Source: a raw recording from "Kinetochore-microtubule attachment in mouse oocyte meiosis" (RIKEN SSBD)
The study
The authors ask how the stability of kinetochore-microtubule attachments is regulated over space and time during meiosis I in mouse oocytes, including the roles of Aurora B/C kinases, phosphatase and bivalent stretching.

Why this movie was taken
It is one of many recordings in a collection made to follow kinetochores and chromosomes in live oocytes, here in a set involving the Aurora B/C inhibitor AZD1152. The archive says the drug was added 3 h after nuclear envelope breakdown. The frame of addition and the stage at the first frame are not recorded, so treatment within this file is uncertain; the set may include untreated controls. It is one of two recordings from the session, probably consecutive; the "1" in the name may mark the first part. Left: confocal maximum projection of 17 planes 1.5 µm apart; green is mEGFP-CENP-C (kinetochores), magenta is H2B-mCherry (chromosomes). Right: transmitted light, middle plane only. Microtubules are not labelled. There are 41 frames, about 5.07 min apart (0 to 202.6 min); 13 are missing and black. Field 30 µm, 0.119 µm per pixel. Depth is lost in projection; images are smoothed, contrast is fixed, bleaching is uncorrected, and whole-field jumps are probably re-centring.

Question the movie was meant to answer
How do the arrangement and shape of chromosomes and the positions of their kinetochores change over time in this oocyte?

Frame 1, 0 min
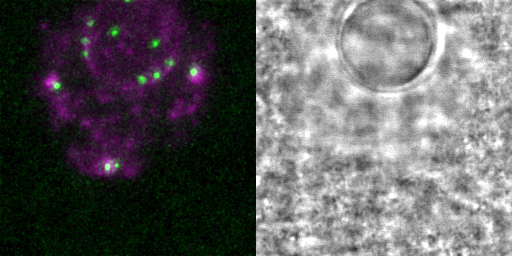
This mouse oocyte appears to be still in prophase I, before nuclear envelope breakdown, with its germinal vesicle apparently intact. Transmitted light shows a large, smooth nucleolus, about 11 µm across, within a zone clearer than the granular cytoplasm. H2B-mCherry is confined to a domain roughly 20 µm wide, as a faint ring around the nucleolus, diffuse patches and a few dense foci at the nuclear periphery, so the chromatin has not condensed into separate bivalents.

CENP-C marks about a dozen spots, some along the nucleolar rim and others in the peripheral foci. A mouse oocyte has 20 bivalents and 40 sister-kinetochore pairs, so many centromeres are probably clustered, superimposed or outside the cropped field. Mouse centromeres lie near chromosome ends beside heterochromatin that gathers into chromocentres, which the brightest foci probably are.

Normally, resumption of meiosis condenses the chromosomes and dissolves the nucleolus and envelope. Microtubules then capture kinetochores, and homologous kinetochores are pulled toward opposite poles, stretching each bivalent. Aurora B/C destabilises incorrect attachments, whereas stretching and phosphatase activity favour stable ones. The set tests this with AZD1152, but nothing here shows whether this oocyte receives it. With no spindle attachments yet expected, this is a pre-attachment baseline.

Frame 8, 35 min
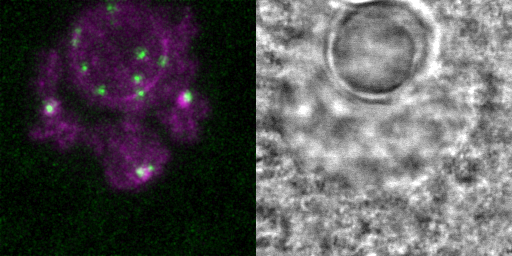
The oocyte still appears to be in prophase arrest, or at least shows no sign of nuclear breakdown: the nucleolus stays sharply bounded and similar in size, and a clearer nuclear zone still stands out from the granular cytoplasm. H2B-mCherry forms a more evident perinucleolar shell and fuller peripheral patches, but no separate bivalents. Modest condensation is possible, but altered depth or orientation could produce the same look.

What changed is centromere geometry. The CENP-C spots kept almost the same pattern to 20 min, but by 35 min those around the nucleolus were rearranged, and the lowest peripheral cluster lay on the other side of the nucleolar axis. The three peripheral clusters retained their chromatin association, so the whole nucleus probably rolled or tilted, perhaps with local chromatin movement. Cytoplasmic actin and microtubule forces can move an intact oocyte nucleus, though a shift of the whole oocyte would look similar. Nothing suggests kinetochores being pulled by a spindle.

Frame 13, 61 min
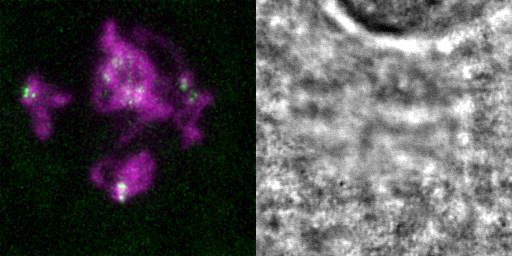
The oocyte has resumed meiosis: it is condensing its chromosomes and dismantling the germinal vesicle, probably under rising CDK1 activity as known from other work. At 41 min the nucleolus is still intact. By 51 min H2B-mCherry has thickened along one side of it and in the adjoining patches; the nucleolus persists, but its far side looks flattened. The fast step falls by 61 min, when the chromatin shell has collapsed into a compact central mass, leaving only a faint arc, and the peripheral chromatin forms dense, separate clumps.

The nuclear envelope probably breaks down between 51 and 61 min. Diffuse CENP-C in the spaces between chromatin stays clearly above the cytoplasmic level through 51 min and by 61 min is no longer above it, as expected if the nuclear pool mixes with the cytoplasm, although the envelope itself is unlabelled. The nucleolus is gone. A broad curved body, wider than the nucleolus and unidentified, now lies beside its former place; the earlier flattening suggests that it was already pressing there, though this is a guess.

CENP-C forms smaller, more numerous spots within the clumps, a change already starting at 51 min, so clustered centromeres are probably separating as chromocentres loosen. Chromosomes remain clumped without a plate or stretched bivalents, so stable bipolar attachment is not evident.

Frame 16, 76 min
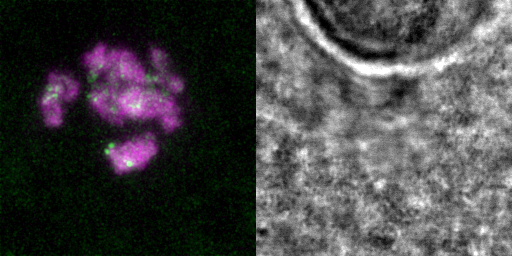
The oocyte gathers its chromosomes after nuclear envelope breakdown while continuing to condense them. The H2B-mCherry territory has contracted from roughly 22 to 17 µm across. The faint arc has gone, and the smooth central mass has broken into lumpy lobes that probably contain individual bivalents still pressed together. The side and lower clumps are tighter and closer to the centre, though the lower one and one side clump remain separate.

The force is not visible, because neither microtubules nor actin is labelled. In other mouse oocytes microtubules nucleate as soon as the envelope breaks down (PMC7253481) and could draw chromatin together. Actin-driven clustering is described in human and pig oocytes, whereas mouse oocytes are reported not to form such a cluster (PMC10014578), so this partial contraction may also reflect condensation and loss of the nuclear space. CENP-C spots are more widely dispersed, with some now distinct at clump margins, so centromere clusters are still separating. No plate or belt exists, and homologous kinetochores cannot be paired up, so bivalent stretching is not evident.

If breakdown was at 51–61 min, addition 3 h later would fall at about 231–241 min, after this file ends; these events therefore probably precede any AZD1152.

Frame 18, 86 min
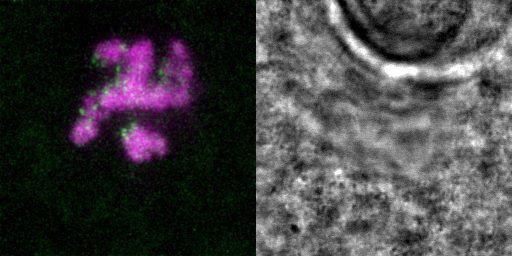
The oocyte is drawing an outlying clump into its main chromosome group, and most visible kinetochores now sit on one face of the chromatin. The gathering is one-sided: the H2B-mCherry territory stays about 17–18 µm in its longest direction but narrows from about 15.5 to 13 µm across, so swivelling clumps may contribute. The side clump nears the main mass by 81 min and appears joined to it by 86 min, though it may only overlap in projection. The lumpy mass has become smooth, thick arms around a bar, probably bivalents packed side by side; the lower clump remains separate.

In that clump, the large CENP-C foci have given way to smaller spots by 81 min, supporting continued centromere unclustering. By 86 min these lie at the edge nearest the main mass, while others line gaps between arms, leaving many chromosome ends kinetochore-free.

In other mouse oocytes, microtubules first form an apolar sphere and chromosomes move over its surface (PMC12457643), which could leave centromeres facing inward. Whether this begins here is open: the granule-poor zone overlapping the chromosomes is no broader than in the germinal vesicle, and rotation could also bring kinetochores to one side. No plate or recognisably stretched bivalents are present.

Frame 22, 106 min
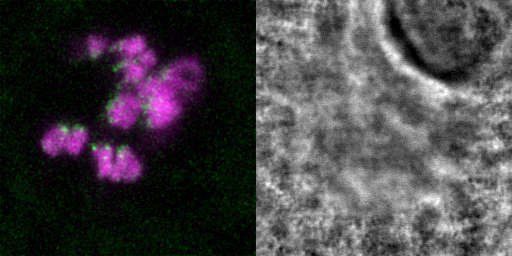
The oocyte has switched from gathering its chromosomes to spreading them outward, with kinetochores facing the space they leave. At 91 min the chromatin is still one branched mass plus the lower clump, whose CENP-C spots sit more clearly on its inner edge. By 106 min, after two missing time points, the bar has split into rounded lobes, the tip of the lower arm has apparently detached, and the H2B-mCherry territory has grown from about 18 by 12 to 21 by 15 µm.

The lobes form an open arc. In the two lower clumps, CENP-C caps the inward ends of finger-like arms, and spots on the main group line its hollow side. This strengthens the inward-centromere reading. Probably a growing microtubule mass pushes arms outward while kinetochores stay near its surface, as chromosomes come to lie on the surface of the spherical early spindle in other mouse oocytes (PMC12457643). The granule-poor zone now broadens past its earlier extent, which fits such a mass, although rotation may have opened the view.

With kinetochores on the same face of each clump, clear bipolar stretching is not evident.

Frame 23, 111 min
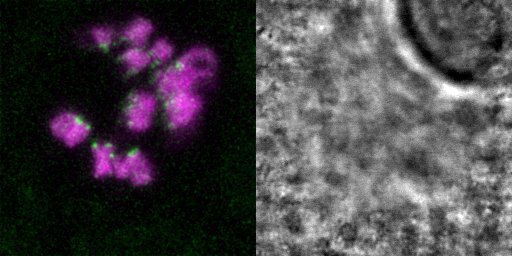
The oocyte is still pushing its chromosomes apart, and individual chromosome bodies are coming free. The H2B-mCherry territory lengthens from about 17 to 20 µm between the upper group and the lower clumps, with little change across. The upper group has resolved into four bodies, and the central lobe has separated from the large side mass. Because gaps open between neighbours in several directions, a whole-field shift cannot explain this. Local tilting could still expose some of the gaps.

Kinetochores keep their inward bias. CENP-C spots still tip the lower arms, line the hollow-facing edge of the central lobe and mark the lower margins of several upper bodies. The lower side clump has lost its two-fingered outline and carries its visible spots on one inward face, as if it had swivelled. This is what an expanding microtubule mass pushing on arms would probably produce, with kinetochores held near its surface. Plate formation and clear bivalent stretching remain absent.

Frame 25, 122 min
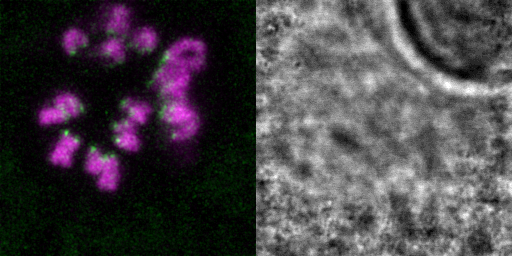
The oocyte is turning its clumped chromosomes into an open ring of smaller units around a nearly chromatin-free hollow, consistent with an early prometaphase belt seen tilted. The H2B-mCherry territory rounds out: its longest dimension grows only from about 22 to 23 µm while its narrowest grows from about 16.5 to 19 µm, so the ring opens while neighbours separate. By 116 min the two lower bodies have come apart, and the central lobe has notched. By 122 min that lobe is a knobbly chain and the lower side clump has split into two lobes, while the four upper bodies spread and the large side mass stays joined.

CENP-C lines the hollow-facing edges of most bodies, including that mass and the central chain. As the narrow lower body moves outward, it keeps two spots at its inward end, about 1.5 µm apart. If these are homologous kinetochores, this bivalent is not being stretched. Probably the unlabelled microtubule mass is still pushing arms outward while kinetochores stay near its surface, without established bipolar tension.

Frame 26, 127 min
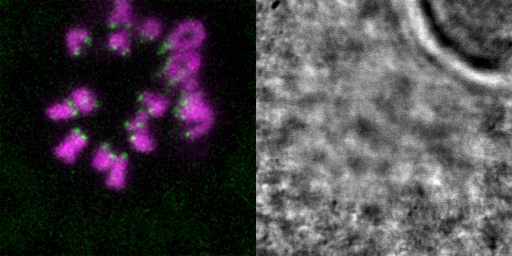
The oocyte is still resolving clumped chromosomes into single units around the hollow, and the large side mass, until now joined, is opening out. That mass lengthens from about 12 to 14 µm along the ring. Its outline narrows between an upper looped body, a second rounded body and a lower one with a free curved arm. The loop, already visible at 122 min, is probably a bivalent closed by chiasmata near both ends. The central chain thins between lobes, and the pair on the opposite side pulls further apart. Unequal movements between neighbours rule out a whole-field shift alone.

CENP-C still faces the hollow: it marks the loop's inner tip, the curved arm's end and, as two spots, the inward side of several bodies. The narrow lower body's two spots are about 1 µm apart, slightly closer than before, so stretching remains unsupported, though tilt could shorten the distance. Probably microtubules continue pushing arms outward, without established bipolar tension.

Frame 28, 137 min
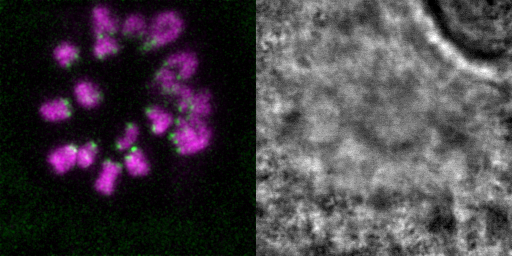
The oocyte has nearly stopped spreading its chromosomes and is mainly individualising and shuffling them around the hollow. The H2B-mCherry territory stays near 22 by 20 µm, yet roughly 15 bodies can now be told apart, approaching the expected 20 bivalents. The central chain breaks by 132 min, and by 137 min the loop has detached from the large side mass, whose middle portion opens into an arc. Along the lower arc, one small chromosome leaves the upright rod-shaped body it had been touching and joins the former narrow lower body on its other side, so bodies still move along the ring independently.

The slender unit freed from the chain carries CENP-C near both ends, about 2.7 µm apart at 132 min and 2.8 µm at 137 min. If these are homologous kinetochores, it is the first candidate for stretching, although a change in tilt could look the same. The upright rod's two spots lie at its inward end, only about 1.4–1.7 µm apart, and most kinetochores still face the hollow, so general bipolar tension remains unlikely. Probably microtubules now reposition chromosomes within an early belt.

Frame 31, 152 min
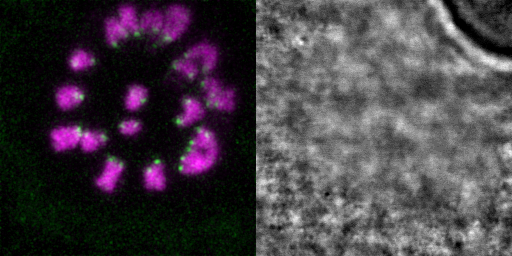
The oocyte is still clearing its chromosomes into a ring, and its large side mass has finally come apart. Over two missing time points, it resolves into a looped upper body, a smaller middle one and a lower C-shaped one. The C shape is probably more than one bivalent, since at least four CENP-C spots line its inner margin. The upper bodies now pack side by side, kinetochores inward. The ring remains about 22 µm across, so this is rearrangement rather than expansion.

One chromosome, apparently from the opposite side, shifts about 4–5 µm more than the field and now overlies the hollow beside the slender unit. Both probably lie above or below the unlabelled microtubule mass.

The slender unit has turned, its end spots closing from about 2.9 to 1.7 µm, which weakens it as a stretching candidate, though tilt could foreshorten it. The two lower bodies' spots stay about 1.3 µm apart. Probably microtubules are still moving chromosomes along the belt, without sustained bipolar tension.

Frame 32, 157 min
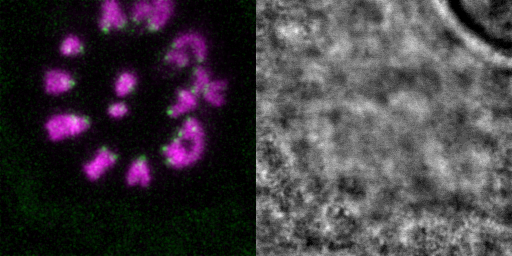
The oocyte is still adjusting individual chromosomes within the ring, with no move toward a plate or general stretching. Against a shared drift of about 2 µm, most bodies keep their places, while those on the lower arc settle roughly 0.5–1.5 µm farther out, slightly lengthening the ring. The pair on the side opposite the large mass closes up until the two overlap, whereas the upper group opens a gap, so neighbours still move independently.

CENP-C remains on hollow-facing ends. One lower body shows two arms splaying outward from its kinetochore-bearing tip; the other swivels, its spots about 1.6 µm apart instead of 1.3, too small a change to indicate tension. The slender unit over the hollow shortens, and its spots close to about 1.2 µm. It is probably tilting, but its candidacy for sustained stretching weakens further.

Probably microtubules keep pushing arms outward while kinetochores engage them weakly or side-on, before stable bipolar attachment; neither attachment type can be seen here.

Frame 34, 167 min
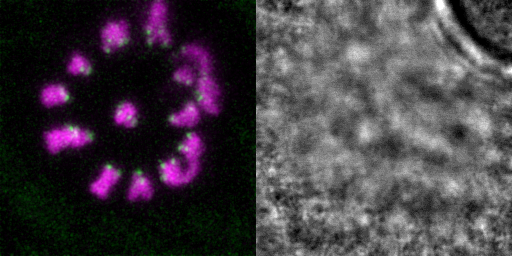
The oocyte still holds its chromosomes in an open ring about 21 µm wide, so expansion has stalled while individual bodies tilt and change neighbours. After allowing for the shared drift, the clearest movement is over the hollow: the slender unit and its companion approach from about 3 to 2 µm apart by 162 min, then appear as one rounded mass with at least three CENP-C spots. They may have met on the surface of the unlabelled microtubule mass, but superposition at different depths looks the same, as would slight rotation of that mass.

The upper pair also narrows into one outline, with about four spots at its inward end. In contrast, the upper loop opens into an arc continuous with the side body, leaving a small separate inner body, and the C shape's gap opens toward the hollow.

Kinetochores still face inward. The two-spotted lower body keeps a spacing near 1.5 µm, and the slender unit's spots, about 1.6 µm apart at 162 min, can no longer be assigned. Microtubules are probably reorienting chromosomes without general bipolar tension.

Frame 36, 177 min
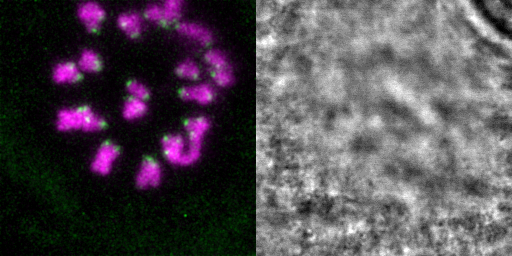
The oocyte is still rearranging bivalents within its early belt, and the contacts that appeared at 167 min were probably mostly overlap in depth. Beyond the shared drift, the rounded mass over the hollow elongates by 172 min, then resolves by 177 min into a slender body and a rounder one. An upper body likewise broadens, then parts into two about 4.5 µm apart. The arc beside the inner body breaks by 172 min and its gap widens, while two bodies across the ring close from about 4.5 to 3 µm.

The slender body carries CENP-C near both ends, about 2.5 µm apart. If it is the earlier slender unit, its stretching candidacy revives, but changing tilt could explain the widening and narrowing. It lies roughly parallel to a pale streak in transmitted light, possibly aligned microtubules, though their identity and depth are unproven. Most other kinetochores still face inward, and the two-spotted lower body remains near 1.5 µm, so general bipolar tension and plate formation remain unsupported.

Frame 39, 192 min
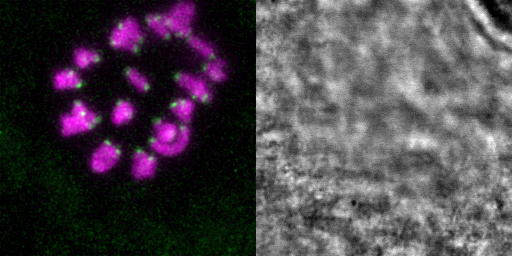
The oocyte is still sorting bivalents within its early belt, but kinetochores are starting to share one axis, and the belt narrows along it. Over the hollow, the slender body separates from its rounder companion (centres about 2, 3, then 4 µm apart), confirming distinct units. Its end CENP-C spots lie roughly 2.6, 2.5 and 2.9 µm apart at 177, 187 and 192 min, with nearly constant orientation. The inner and neighbouring side bodies become one elongated outline by 187 min, with CENP-C at its ends, about 4.1–4.3 µm apart and parallel to the slender body. By 192 min two upper bodies also form one outline with kinetochores on opposite faces. Early bipolar attachment of a few bivalents is therefore possible, although these last two outlines may be superposed neighbours, and tilt or unstretched rods remain alternatives. The pale streak shortens, then fades, so it offers little support for aligned microtubules.

Beyond these, the C shape releases a two-spotted body by 187 min; the remainder curls around a denser centre, probably overlapping bivalents.

The ring stays about 23 µm in its long direction but shrinks from about 21 to 18 µm along the slender body's axis by 192 min. Bodies may be moving toward a future equator, or the belt may be tipping toward an edge-on view. Most kinetochores still face inward, and the two-spotted lower body remains near 1.5 µm, so bipolar tension is not general.

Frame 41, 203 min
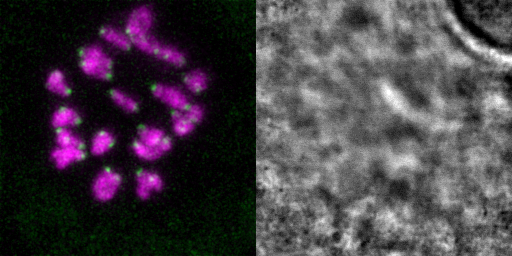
The oocyte ends the recording with several bivalents presenting kinetochores at opposite ends along a shared axis, while its whole chromosome belt turns. The slender rod's end CENP-C spots lie about 2.9, 2.5, then 3.3 µm apart. By 203 min its larger neighbour carries spots about 4.7 µm apart within about 10° of the same direction, and an upper body has spots on opposite faces roughly 3.4–4.3 µm apart. This is the clearest sign so far of an emerging spindle axis and early bipolar tension. The slender rod's fluctuation still fits intermittent tension or changing tilt, and the larger bodies may hold overlapping bivalents.

Between 198 and 203 min bodies around the ring shift in one rotational sense by about 11°, and the rods turn the same way, so spindle or whole-oocyte rotation is likely. The pale streak reappears sharply between the rods, roughly parallel to both; its earlier fading was probably focus, and aligned microtubules again become plausible.

Tension is not general: the lower body's two spots stay near 1.6 µm and face inward, and its neighbour splays two arms outward. The recording ends without a plate about 142–152 min after probable envelope breakdown. That is not a delay, since other mouse oocytes need 3.4 ± 1.3 h to build a stable bipolar spindle (PMC7253481). If the archive timing applies, AZD1152 had not been added.

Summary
This oocyte resumed meiosis and built an open chromosome belt, but it did not reach a plate. Until about 51 min it held a prophase-like nucleus, with chromatin around a persisting nucleolus and CENP-C clustered at the nucleolar rim and in peripheral foci. Nuclear envelope breakdown probably fell at 51–61 min, when the nucleolus disappeared, diffuse nuclear CENP-C was lost and chromatin collapsed into clumps.

The chromosomes gathered from about 22 to 17 µm by 76 min, and by 86 min kinetochores were biased to one face. From 91 to 122 min the clumps spread from about 18 by 12 µm into a ring of about 23 by 19 µm, which then rounded out. Arms pointed outward and kinetochores inward, probably because an unlabelled microtubule mass pushed on the arms. After about 137 min expansion stalled while bodies separated, tilted and changed neighbours. From 187–192 min a few bodies carried kinetochores at opposite ends along one axis and the ring narrowed along it; the whole belt turned by about 11° at the end.

Stable attachment normally requires homologous kinetochores to be pulled apart; only those few late candidates fit that. The file ends about 2.4–2.5 h after breakdown, when many mouse oocytes have not yet built a stable bipolar spindle (3.4 ± 1.3 h, PMC7253481). If the archive timing applies, no AZD1152 was present.

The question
The movie answers the question partly. Chromosomes went from a perinucleolar shell (0 min) to a gathered mass (86 min), then to an inward-facing ring of separate bodies (127 and 157 min). Their shapes became lobes, loops, rods and splayed arms, while kinetochores went from a few clusters to many spots on hollow-facing ends, and finally, on a few bodies, to opposite ends.

Arrangement and kinetochore polarity are clear. Bivalent stretching is not: one rod's end spots varied between about 1.2 and 3.3 µm, and tilt could explain this. Projection, missing frames and unmatched kinetochore pairs prevent a full count of 20 bivalents. Attachment stability and drug response are not answered, since neither microtubules nor a confirmed treated interval is shown.

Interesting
First, kinetochores became polarised by about 86 min, before the chromosomes had separated, and kept facing inward as the clumps split. The granule-poor zone broadened only later, by 106 min. Early microtubule contacts may orient clumps before bivalents are individualised. I am fairly confident of the pattern and less so of the cause. Imaging labelled microtubules with and without nocodazole would test it.

Second, at 203 min the slender rod, its larger neighbour and an upper body carry CENP-C at opposite ends or faces along similar axes, roughly parallel to the pale transmitted-light streak. The slender rod lies inside the ring, and in other mouse oocytes chromosomes that move to the inner region of the equator stretch earlier than outer ones (PMC12457643). A few bivalents may therefore bi-orient before the rest. Longer recordings of other oocytes from this session open with many bivalents opposed along one axis, so this is a plausible next step. Confidence is moderate at most, because overlap or unstretched rods could mimic this. Three-dimensional kinetochore tracking with a microtubule label, then a cold-stability assay, would help.

Third, a large, sharply bounded body is plain at the field edge from 61 min and stays in view to the end, beside but outside the belt; the nucleolus already looks flattened on that side at 41–51 min. It is unlikely to be a nucleolar remnant: another oocyte from the session shows a similar body beside two intact nucleolus-like spheres. It may be an oil droplet left by microinjection. This is a guess; a lipid dye and uninjected controls would decide.

